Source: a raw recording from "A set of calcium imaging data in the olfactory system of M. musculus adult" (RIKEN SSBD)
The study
The authors use in vivo two-photon GCaMP imaging at several stages of the adult mouse olfactory system (sensory neuron cell bodies, their axon terminals in glomeruli, mitral/tufted cells) to compare activity during nasal airflow and during odors at several dilutions.

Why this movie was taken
It is one recording of many in that collection, an odor trial in an anesthetized mouse. GCaMP3 (brighter when calcium rises) reports mitral/tufted cells in the olfactory bulb; that these are dendrites in glomeruli is inferred. The odor, benzaldehyde 1:1000, is inferred from the file label "Bz1000". Both panels show the same 414 x 32 µm strip, 0.66 µm per displayed pixel. Top: fluorescence in gray, fixed contrast, lightly smoothed. Bottom: dF/F against the mean of 1-6 s, 4 µm blur: black no change, red +30%, yellow +80%, white +150% or more, blue -25%, cyan -50%. There are 488 frames, 0.082 s apart, each the mean of 2 scans, covering 0.0-39.9 s. Odor timing is unknown and no breathing trace is supplied. Motion, bleaching and detector offset are not corrected, so shifts or drift can appear as dF/F changes.

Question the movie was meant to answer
Does mitral/tufted cell calcium change during a trial with this odor, and if so when and where along the strip?

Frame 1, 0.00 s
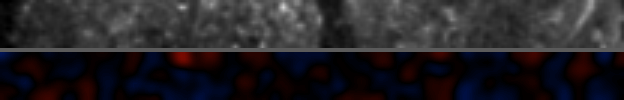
Mitral and tufted cells carry the olfactory bulb's output, and here GCaMP3 reports their calcium, probably in the apical dendritic tufts that fill glomeruli. From other work, sensory axons expressing the same odorant receptor converge on a glomerulus and release glutamate onto these tufts. Depolarisation and back-propagating spikes then admit calcium, while periglomerular and short-axon cells restrain the response and granule cells inhibit the lateral dendrites. Because each glomerulus inherits one receptor's tuning, an odor such as benzaldehyde should excite some territories and leave others silent or suppressed. Nasal airflow alone can also drive the circuit, through mechanosensitive sensory neurons and breathing.

The labelled neuropil is finely mottled, as expected for tangled dendrites. A dark gap divides it, probably a blood vessel or unlabelled tissue between glomeruli, and a thin curved process near one end may be a dendrite. A strip 414 µm long could cross several glomeruli, but their borders are not clear.

The cells appear to be at rest: dF/F shows only weak, scattered rises and falls, with no whole territory changing together. One slightly stronger patch is small enough to be noise or local movement. The trial will test whether odor produces a coordinated, sustained calcium change above this background.

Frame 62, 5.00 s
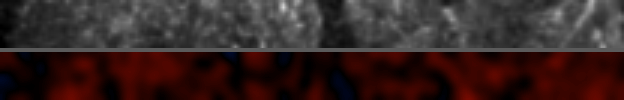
The mitral and tufted cells show a weak, regular rhythm rather than an odor response. Their calcium signal rises and falls about 2.9 times a second, by roughly 5% either side of baseline, in every labelled stretch. This is within the 2-4 Hz breathing range of anesthetized rodents [PMC7378796], so each cycle is probably one breath, with airflow driving the glomeruli through mechanosensitive sensory neurons. No breathing trace confirms it. The broad rises near 0.8 and 5.0 s are single peaks of this rhythm, not odor onset.

The opposite end, the neuropil beyond the gap and the far stretch by the thin process swing together. The stretch ending at the dark gap runs slightly ahead, by about 50 ms, so one stretch can be falling while another is still rising. Tufts sharing a glomerulus probably receive common input whose timing within the breath differs between glomeruli. Borders recur between stretches roughly 85-130 µm wide, somewhat wider than the median mouse glomerulus of about 78 µm [PMC12686850]. The difference in timing argues against a uniform brightness change, and sideways movement at this rhythm is below 0.1 µm, but small depth shifts remain possible.

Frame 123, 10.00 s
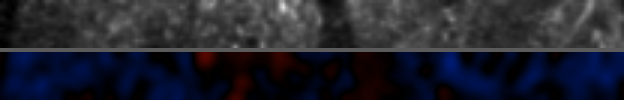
The mitral and tufted cells still show no odor response, and the probably breath-paced rhythm continues at about 2.9 cycles a second. Averaged over each second, the opposite end and the neuropil beyond the gap stay within about 3% of baseline. The shared high at 5 s and low at 5.8 s are a peak and a trough of different cycles, so they need no pause in sensory input.

The stretch ending at the dark gap, about 85 µm wide, adds a slower change of its own. From about 8.5 to 9.5 s its average sinks some 5% below baseline and then recovers, while the neighbour across the gap stays near baseline. This could be a brief spontaneous fall in tonic drive or a spell of local inhibition. Its outer border recurs at the same place, which supports tufts sharing one glomerulus's input. The far stretch shows only weak lows of 3% or less when averaged over a breath or two. None of this lasts long enough to suggest odor-driven suppression, so either the odor has not arrived or these glomeruli respond too weakly to show it.

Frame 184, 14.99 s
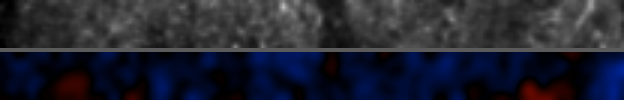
The mitral and tufted cells still show no sustained odor response by 15 s. Their breath-paced swings go on at about 3 cycles a second, and the average of each territory stays within a few per cent of baseline.

The stretch ending at the dark gap is again the least steady. It drops about 8-9% at 10.8 and 14.2 s and rises by a similar amount at 13.4 s, each change lasting no more than a cycle or so, and its average slips to a few per cent below baseline. The small raised patch near the thin process at 15 s lies inside a far stretch whose average is still at baseline.

The repeating border still fits tufts sharing one glomerulus. The brightest spots beside the gap fade at both troughs, as a small shift in depth could do, but the gap itself does not measurably narrow then and the tissue hardly moves sideways. Airflow-driven or spontaneous activity is therefore at least as likely as movement, and breathing could contribute to both. Neither the rise nor the troughs last long enough to mark odor excitation or suppression.

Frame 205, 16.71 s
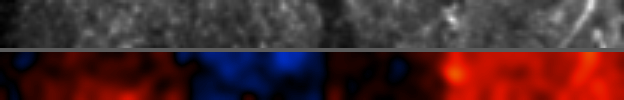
The mitral and tufted cells of the far stretch have switched on, giving the first calcium rise clearly above the breath-paced swings. Their tufts are still at baseline at 16.38 s, are about 10% up within a tenth of a second, and by 16.71 s about 120 µm of neuropil has risen together by roughly 25%. The thin process brightens too, consistent with its being a dendrite in the same active group.

The rise stops sharply at a bright cluster, while the neuropil between there and the dark gap stays near baseline. This edge, and the unchanged gap and process positions, make movement a poor explanation. Sensory axons probably began driving these tufts in synchrony as an inhalation carried odor in, although a strong airflow response is possible until the rise proves sustained.

The opposite end rises by about 7%, no more than an ordinary breath-paced swing so far. The stretch ending at the gap stays lowered, but its dip was present by 15.24 s, before this excitation, so lateral inhibition from the newly active cells cannot have started it.

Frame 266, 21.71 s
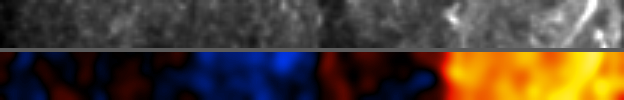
The mitral and tufted cells of the far stretch mount a strong, sustained response. Their calcium climbs over several breaths from about 25% to 80% above baseline by 18.4 s, peaks near 85% at about 19.5 s, and is already easing steadily, to roughly 70% by 21.71 s. Ripples of about 6% either side of the trend repeat some three times a second, so sensory drive is probably renewed with each breath. GCaMP3 signals from brief firing fade within about a second in other work, so continuing drive favors odor over a passing airflow response. The easing could be receptor adaptation, presynaptic inhibition or weakening odor.

The thin process exceeds 100%, supporting its identity as an active dendrite. Activity still stops at the bright cluster, with the neighbouring neuropil near baseline.

The opposite end jumps to about 15% at 16.79 s, loses this by 17.3 s, then stays about 5% below baseline until nearly 21 s. The stretch ending at the gap sinks to about 16% below baseline near 18.5 s, twice as deep as its earlier slow dip allowing for the breath ripple. Lateral inhibition recruited by the odor could explain both dips. Bleaching cannot, since the opposite end recovers, and the neighbour across the gap does not dip.

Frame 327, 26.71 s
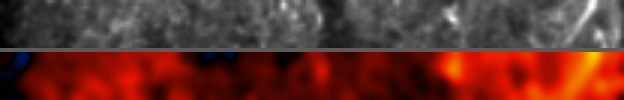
The mitral and tufted cells of the far stretch keep losing calcium gradually, then start to drop fast. Their breath-averaged signal slides from about 70% above baseline to 50% by 25.8 s, roughly 5-6% each second. The brief highs near 22.5 and 25.1 s are peaks of the three-per-second ripple, not recoveries, and show that each breath still re-excites the tufts. A slow slide under continuing drive fits sensory-neuron adaptation [PMC4585128], with presynaptic inhibition also possible. From about 26.4 s the signal falls much faster, reaching about 32% at 26.71 s, as if odor delivery had stopped. The thin process and the edge by the bright cluster stay above the neuropil between them.

The stretch ending at the gap recovers gradually and is back at baseline by about 25 s. The opposite end climbs to 11-14% above baseline by 24-26 s, with peaks near 19% on single breaths. Both changes begin while the far stretch is still strongly active, so they do not need release from inhibition after the odor. The dark gap also brightens by about 10%, so some of this rise may be background or slow drift in depth. Bleaching or a uniform brightness loss cannot explain the far stretch's fall.

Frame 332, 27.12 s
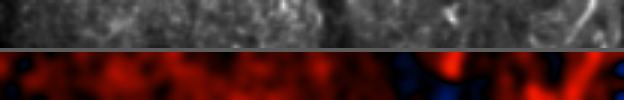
The mitral and tufted cells of the far stretch lose most of their remaining calcium signal. Averaged over a breath, the stretch goes from about 30% above baseline at 26.71 s to 10-15% by 27.12 s, with some neuropil near the bright cluster already at baseline. The fall halves the signal in about half a second, a pace compatible with sensory drive ending and calcium and GCaMP3 then relaxing. Pumps and buffers would be clearing the tufts.

The drop is uneven because the breath rhythm rides on it: a sharp step at 26.79 s, a small rebound at 26.96 s and another step by 27.12 s, spaced about a third of a second apart. The opposite end dips and rebounds by a few per cent in the same cycle and keeps an average of about 14% above baseline. The stretch ending at the gap holds at about 10%. These steady neighbours mean that a uniform dimming cannot explain the fall.

The cluster and the thin process remain about 20-25% raised, having started higher than the neuropil, perhaps also with slower clearance or residual firing.

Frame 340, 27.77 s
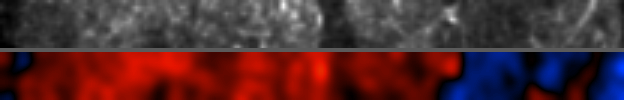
The mitral and tufted cells of the far stretch have now fallen past baseline. The stretch as a whole crosses zero at about 27.45 s and reaches roughly 5% below its pre-response level by 27.69-27.77 s, deeper next to the cluster. The thin process fades over about half a second, from about 30% to near baseline, a pace compatible with calcium clearance and GCaMP3 decay once firing stops. It reaches baseline about 0.3 s after the neuropil.

The drop stops at the bright cluster, which is still about 10% raised, so the glomerulus that was probably driven by odor is now the one that goes low. Loss of sensory drive, after-hyperpolarisation or lingering inhibition could lower resting calcium this way. The stretch ending at the gap and the opposite end stand about 17% above baseline at 27.77 s, at the crest of a breath cycle, and average about 10-15%. That rules out uniform bleaching. They may be receiving airflow input or losing inhibition, though the opposite end was already raised before the odor response ended, and slow depth drift could contribute. So far the low has lasted a third of a second, so post-odor suppression must persist to be convincing.

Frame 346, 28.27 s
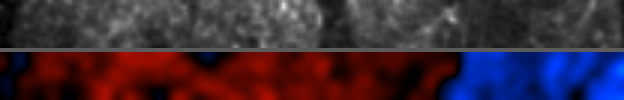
The mitral and tufted cells of the far stretch keep sinking below their pre-response calcium level, and the thin process now joins them. The process crosses baseline at about 27.8 s and is 12% below it by 28.10 s, so the dendrite follows its surrounding neuropil by a few tenths of a second. By 28.27 s the whole stretch averages about 15% below baseline.

The other territories stay raised while this one falls. The opposite end swings between about 7% and 22% above baseline in single breath cycles, peaking at 28.10 s, and the stretch ending at the gap swings between about 7% and 18%. The bright cluster, now almost back to baseline, still marks the edge. This contrast argues against uniform dimming and fits a glomerulus-specific undershoot, probably from lost sensory drive plus after-hyperpolarisation or local inhibition. The low has lasted less than a second, so a local depth shift remains possible.

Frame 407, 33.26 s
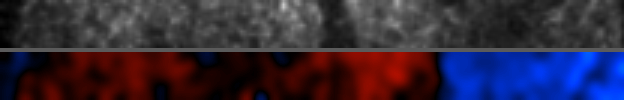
The mitral and tufted cells of the far stretch stay suppressed below their pre-response level. The stretch settles at about 19-20% below baseline by 29.5 s and holds there to 33.26 s, with the thin process lower still, at about 23%. That meets the persistence test I set. Its breath-paced swing also shrinks to about a quarter of its pre-odor size while the opposite end swings as strongly as before. Weaker breath-locked input therefore probably accompanies the lower resting calcium, with receptor adaptation, after-hyperpolarisation or inhibition as possible causes.

The bright cluster also dims and joins the low territory by 29.90 s, so the border moves about 7-10 µm to its gap side and then holds. The cluster may belong partly to this glomerulus, but in the companion valeraldehyde trial it brightens with the neighbour on its gap side, so it probably lies on the boundary. A lasting depth shift could also fade it.

Other territories remain active. The opposite end averages about 13% above baseline, with crests near 20% on single breaths, and eases late. The neuropil between gap and cluster, nearly inactive during the odor response, rises from about 10% to 15-20% and crests at 27% at 31.63 s, possibly released from inhibition. Uniform bleaching cannot explain this contrast.

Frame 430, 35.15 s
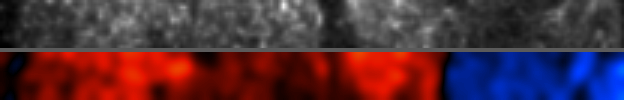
The mitral and tufted cells on both sides of the dark gap stay raised while the formerly driven far stretch stays suppressed. The neuropil between gap and cluster crests at about 32% on one breath at 33.84 s and averages about 20% above baseline, holding the level it had already reached. The opposite end averages about 9%, crests near 17-20% on single breaths, and ends on one of those crests at 35.15 s. The stretch ending at the gap averages about 12%, crests just ahead of the others and slips back between. These swings follow the breath rhythm, so airflow probably paces all three, while the higher average between gap and cluster is its own. Reduced lateral inhibition could help sustain it.

The far stretch recovers slightly, from about 19% to 15-17% below baseline, so its low has now lasted over seven seconds. The thin process stays lowest as a narrow band, which could be low dendritic calcium or a small lasting displacement. Slow tilt in depth could also exaggerate the contrast between territories, though the stable sharp border favors a glomerular difference.

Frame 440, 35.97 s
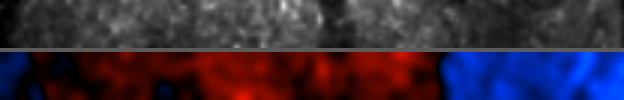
The mitral and tufted cells of the formerly driven far stretch stay suppressed, now for about eight seconds and averaging about 16-17% below baseline, with the thin process still among the lowest parts and the border fixed. Probably their tonic drive has not returned.

Outside it, the territories keep following the breath rhythm without changing much on average. The opposite end runs through two full cycles, between about 20% and 4% above baseline, and ends in a trough at 35.97 s. The stretch ending at the gap crests slightly earlier in each cycle, so it stands at 13% and rising when the opposite end is near baseline. This is the lead it had before odor, not a handover of activity. The neuropil between gap and cluster swings between about 12% and 22%.

The dip of most of the strip at 35.31 s and its rebound by 35.46 s belong to the same rhythm. A half-cycle lasts about 0.16 s, and GCaMP3 can follow it only as a small ripple on its slower signal. Airflow-locked calcium, with some breathing movement, is the likely source.

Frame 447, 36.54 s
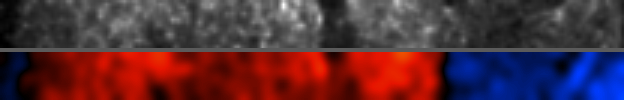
The mitral and tufted cells outside the far stretch remain raised and breath-paced, with two crests in this half second. The opposite end reaches about 16% above baseline near 36.13 s and again at 36.46-36.54 s, and the neuropil between gap and cluster reaches 25% and then 27%. The stretch ending at the gap peaks just before them, at 18-21%, and is already easing as they crest. Its average is somewhat higher than a second earlier, about 16%. A shared airflow input reaching several glomeruli at slightly different moments fits this pattern.

The dip of most of the strip near 36.38 s lies between those two crests, and includes the already low far stretch. It recurs with every cycle, so it is probably the low phase of a breath rather than an isolated flicker, although movement with breathing may add to it.

The far stretch remains suppressed up to the same sharp border. It ends about 13% below baseline, but that crest is within its breath ripple and does not yet show recovery. The thin process stays among the lowest parts.

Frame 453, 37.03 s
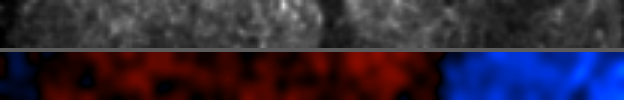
The mitral and tufted cells outside the suppressed far stretch lose part of their raised signal. The neuropil between gap and cluster falls from 27% above baseline to about 20% over one cycle and then to 10% at 37.03 s. The stretch ending at the gap holds near 13-19% until 36.87 s and then drops to about 6%. The successive crests of the neuropil between gap and cluster are getting lower, so this is more than a single trough, and waning airflow or spontaneous drive is possible.

The opposite end runs through one full breath cycle meanwhile: it drops to 5% at 36.70 s, recovers to 15% by 36.87 s and drops to 5% again at 37.03 s. The stretch beside it is near its own crest at 36.70 s because it leads the rhythm, which makes the two look opposed across their recurring border.

The formerly driven far stretch stays suppressed to its fixed edge. Its signal moves between about 14% and 18% below baseline in the same cycle, ending at the lower value, so neither recovery nor stronger inhibition is established. The thin process remains the lower part.

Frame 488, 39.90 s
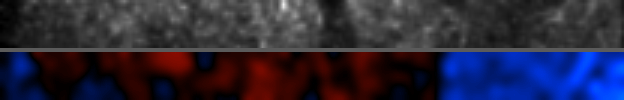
The mitral and tufted cells of the far stretch end the trial still suppressed, about 17% below their pre-response calcium level some 12 s after crossing baseline. The border stays fixed and the thin process, at about 23% below, is still among the lowest parts. Tonic drive to this glomerulus has probably not returned, although a lasting depth shift could deepen the low. Accumulating bleaching fits poorly, because the stretch has crept up a few per cent from its lowest level.

The opposite end and the neuropil between gap and cluster continue to swing together about three times a second, at the rate seen before the odor. Their crests are now mostly 10-18% above baseline and their averages about 8-10%, so the decline at 37.03 s was partly a trough and partly a lasting step down from the earlier level. The far stretch lightens by a few per cent on the same breaths, while the stretch ending at the gap peaks slightly earlier. Breathing movement may contribute to these swings, but a uniform brightness change would not give different timing.

Overall, one territory shows a convincing, probably odor-driven excitation, from about 16.5 to 27.4 s, followed by a lasting undershoot. Small dips elsewhere early in the odor response are probably inhibition, and the later slow rises remain ambiguous.

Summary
Mitral and tufted cells carry the olfactory bulb's output. From other work, sensory axons sharing one odorant receptor excite their tufts within one glomerulus, while local interneurons restrain them. GCaMP3 here reports the resulting calcium.

Until about 16.4 s, stretches of neuropil roughly 85-130 µm wide swing by about 5% at 3 cycles a second. This is within the 2-4 Hz breathing range of anesthetized rodents [PMC7378796], so airflow probably paces them. One stretch leads the others by 50-75 ms. From 16.46 s about 120 µm of neuropil, including a thin process that is probably a dendrite, rises together up to a sharp border. Its calcium peaks near 85% above baseline at about 19.5 s, eases by 5-6% each second with a ripple on every breath, and falls quickly from 26.4 s. This probably reflects odor-driven input that is renewed by each breath, adapts and then stops.

The same stretch crosses below baseline by about 27.45 s, reaches about 20% down by 29.5 s and stays near there, about 17% down at 39.90 s. Other stretches dip early in the response and later rise by 10-20% on average.

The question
Yes for the change, its time and its place: one far stretch by the thin process is excited from about 16.5 to 27.4 s. The frame at 16.71 s shows the start and border, those from 18.35 to 22.53 s the peak and slow decline, and those at 26.71-27.12 s the fall. The stretch then stays low (28.27, 35.15 and 39.90 s).

Attribution to benzaldehyde is probable but unproven, because odor timing is unknown and there is no blank trial. In the companion valeraldehyde trial of the same strip, a different stretch switches on at 16.1 s and falls steeply after about 26 s. This supports an odor pulse of about 10 s and odor-specific glomeruli, and shows that the far stretch is not simply excited by any airflow change.

Weak suppression elsewhere is probable. The opposite end falls about 5% below baseline from 17.5 to 20.9 s after a brief rise, outside its earlier second-by-second range. The stretch ending at the gap deepens to about 10% below baseline on average, though its dip began before the odor response.

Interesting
1. The excited stretch stays below its starting level for about 12 s, and its breath ripple shrinks too. The parts that rose most tended to fall most. Lost tonic drive, after-hyperpolarisation or lingering inhibition could cause this. I am moderately sure the low is real and unsure of its cause, since the dark gap slowly narrows and a slow depth drift is possible. In the valeraldehyde trial a more strongly excited stretch dips only briefly, so excitation alone does not guarantee a long low. Repeated trials with a calcium-independent red marker, sensory-terminal imaging and local GABA-receptor block would separate these.

2. Excitation and undershoot share nearly one border, and the valeraldehyde trial changes neighbouring stretches at nearly the same borders. This strongly suggests glomerular boundaries with little lateral spread of excitation. The bright cluster on the border brightens in both trials, so it may be a boundary cell or mixed tufts. A z-stack with labelled periglomerular nuclei would test it.

3. Neuropil between the gap and the border, nearly quiet during the odor response, averages 15-20% above baseline from about 29 to 37 s and then subsides. It could be released from inhibition or receiving more airflow input. Confidence is low because the unlabelled gap also brightens by about 10%, so background or drift contributes. Recording breathing, varying airflow without odor and silencing short-axon cells would test this.

